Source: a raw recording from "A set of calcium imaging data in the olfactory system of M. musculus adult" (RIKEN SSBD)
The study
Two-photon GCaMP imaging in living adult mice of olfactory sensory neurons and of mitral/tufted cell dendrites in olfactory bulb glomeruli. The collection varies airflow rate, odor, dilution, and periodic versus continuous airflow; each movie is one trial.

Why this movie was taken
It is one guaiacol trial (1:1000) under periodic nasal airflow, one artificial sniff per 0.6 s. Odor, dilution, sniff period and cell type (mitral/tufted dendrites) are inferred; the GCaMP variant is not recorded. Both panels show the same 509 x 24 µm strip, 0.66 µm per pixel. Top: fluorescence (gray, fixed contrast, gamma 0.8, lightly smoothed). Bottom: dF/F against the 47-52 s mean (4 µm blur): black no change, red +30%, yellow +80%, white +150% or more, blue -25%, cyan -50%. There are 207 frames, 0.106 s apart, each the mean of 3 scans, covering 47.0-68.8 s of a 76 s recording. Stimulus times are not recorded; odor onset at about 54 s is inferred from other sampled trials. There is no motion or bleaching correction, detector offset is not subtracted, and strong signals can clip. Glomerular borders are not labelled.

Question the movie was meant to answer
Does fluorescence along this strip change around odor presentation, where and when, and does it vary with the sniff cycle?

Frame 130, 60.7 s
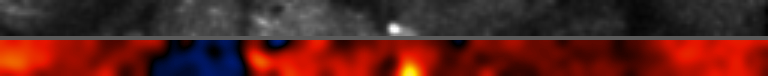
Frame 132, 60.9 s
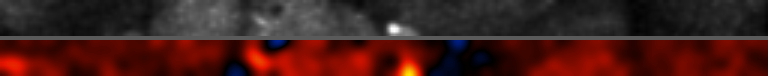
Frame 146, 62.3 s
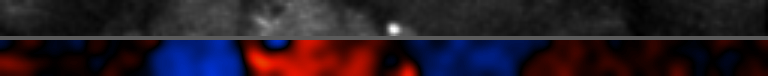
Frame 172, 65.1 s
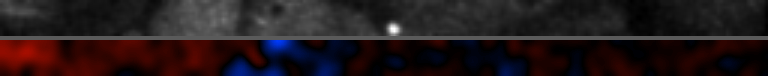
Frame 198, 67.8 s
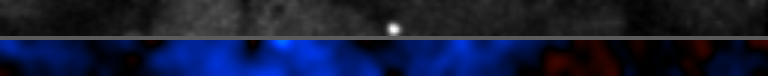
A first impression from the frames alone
One glomerulus loses its sniff rhythm after odor, stays tonically raised for seconds, then sinks to its old trough level. Frames: before odor this glomerulus swung about 20% either way on every sniff. After the last odor burst it holds about +15-25% with only a few percent of ripple, passes baseline near 65 s and reaches about -25% at 68.8 s. Across a sharp border, its narrow neighbour keeps cycling. Loss of rhythm and slow decline are therefore separable: the rhythm is already gone while calcium is still high. The late ripple is least low when the neighbour is in trough, nearly half a cycle from its own pre-odor peak. Inference: sniff-timed sensory input to one glomerulus is silenced (receptor adaptation, depletion, presynaptic inhibition), while a slower tonic excitation or calcium load decays on its own. The end level may be what this glomerulus looks like without sniff input, rather than active suppression.

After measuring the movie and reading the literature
Glomerulus stops following sniffs after an odor
In one trial, after about six seconds of odor, one unit of a mouse's smell map almost stopped following the sniff rhythm and its calcium signal slid steadily down for eight seconds, while the unit beside it kept its beat and other units lost part of theirs.

This is one glomerulus in one trial. No repeat, blank or other-odor trial could be opened, and no sensory-input or structural channel exists, so the cause is untested.

In clean air, pulsed nasal airflow made most of this strip beat at 1.67 Hz. The gap-containing glomerulus (B) swung with an amplitude of 18.4% and its narrow neighbour (A) with 17.2%, almost in phase. Guaiacol signals began at about 54.6 s and the last burst was near 60.2 s.

After odor the two diverge. B keeps 1.9%, a tenth of its rhythm; A keeps 15.0%. In 13 of 13 post-odor cycles B's swing is below the smallest of its 12 pre-odor cycles; in A this is true of 1 of 13. Of 30 tiles with a clear pre-odor beat, 7 lose more than three quarters of it, and all 7 lie together over B. B meanwhile falls almost in a straight line from about +18%, crosses baseline at 65.0 s, and averages -19.5% in the last second, equal to its pre-odor troughs. It is still falling, so this is not shown to be a floor.

Averaging and blur act on every territory and cannot remove B's rhythm alone. Focus, bleaching and clipping fit poorly: A is intact, raw gray repeats the result, and B's late texture matches its old troughs (r = 0.85), although agreement was weaker just after odor (0.79, or 0.63 with the edge). Saturation cannot be the reason, because rhythm is missing at baseline fluorescence.

Two corrections to the first reading. C and D also lose rhythm in 13 of 13 cycles, keeping 44% and 38%, so B is an extreme and not an isolated case. And B's rhythm was already shrinking during odor.

The first reader inferred silenced sensory input. I prefer depressed sniff-driven drive plus a fading tonic signal, but only at about 50%. A simple adaptation account predicts most loss where odor response is largest, and no such relation appears (rank correlation 0.08 and -0.05). Local inhibition remains a serious rival at about 30%; the half-cycle-shifted ripple that would support it is barely above noise.

The record has no paper text and the likely paper was not retrievable. The nearest work opened, PMC8059884, reports glomeruli whose glutamate input is tonic or inhalation-locked, sometimes returning slowly after odor. Habituation after long odor exposure is known (PMC4585128). What remains as new is a clean-air rhythm lost beyond the odor next to an intact neighbour, seen once.

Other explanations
1. Active inhibition of B's output dendrites, growing over seconds and cancelling the rhythm. For: loss does not follow odor strength; residual ripple near antiphase in all 4 B subregions; level still sinking. Against: ripple barely above noise; 0 late frames below the lowest pre-odor frame. Untested directly. About 0.3.

2. Saturation, slow calcium handling or sustained firing masking a normal rhythm. Against: the rhythm is missing at and below baseline fluorescence. May explain the tail, not the loss. About 0.05 as a complete account.

3. Focus or position drift. Against: late B texture correlates 0.85 with its pre-odor troughs (A 0.82; split-half 0.96), bright-body brightness 0.696 to 0.689, A keeps rhythm and mean. For: texture agreement is weaker at 61-63 s (B 0.79, B with edge 0.63; a bright odor-lit streak is present), the body centroid moves about 1 display pixel during odor and partly saturates (5-7% of its pixels), and there is no structural channel. About 0.05.

4. Weaker airflow after odor, with glomeruli differing in threshold. For: 24 of 30 tiles keep under 70%; A's phase also moves by about 24 deg. Against: A keeps 87%. About 0.08.

5. Bleaching, clipping or display processing. Against: A, D and E end near their pre-odor means; raw gray repeats the result. About 0.02.

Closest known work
Nearest opened: PMC8059884 (passages read). Same: glomerulus- and odor-specific mixtures of inhalation-locked and tonic glutamate signals, prolonged rises that return slowly after odor, glomeruli without respiratory coupling during odor. Left as new: loss of an existing clean-air rhythm that outlasts the odor, beside a neighbour that keeps it.

PMC4585128 (passages read). Same: odor exposure depresses later glomerular responses, attributed to the periphery. Differs: 30 s exposure, 1 s test pulses, recovery over minutes, no airflow rhythm.

PMC7378796 (passages read). Same: clean-air sniff locking in sensory neurons and mitral/tufted cells, including calcium signals. Differs: no post-odor loss in the passages read.

PMC6597857 (passages read). Same: artificial inhalation, prolonged mitral excitation often longer than 4 s, phasic clean-air suppression. Differs: 0.25 Hz inhalation, no loss of rhythm in the passages read.

PMC3610170 (passages read). Same: clean-air sniff modulation. Differs: no post-odor loss in the passages read.

PMC8474650 (not opened, abstract only). Same: bulb contributes to odor adaptation. Differs: clean-air rhythm not addressed in the abstract.

Patterson et al. 2013, odor afterimages, is a recalled lead; not found.

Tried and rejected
Drift, focus, bleaching, saturation, duplicate frames and display scaling were checked and do not explain B. Exponential versus linear decline: indistinguishable. Loss scaling with odor response: not found. Antiphase ripple: similar in all B subregions but marginal, not relied on; a small rhythm (2% injected) can cancel against it, so losses are known only to a few percent. 'Only one glomerulus' rejected for partial loss. 'Reached its floor' not accepted.

Raw data processing: averaging 3 scans gives 0.106 s frames against a 0.6 s sniff, about 5.7 frames per cycle, and the 4 um blur applies to all territories, so neither removes rhythm in B alone. The excerpt ends at 68.8 of 76 s, so recovery and the final level are hidden.

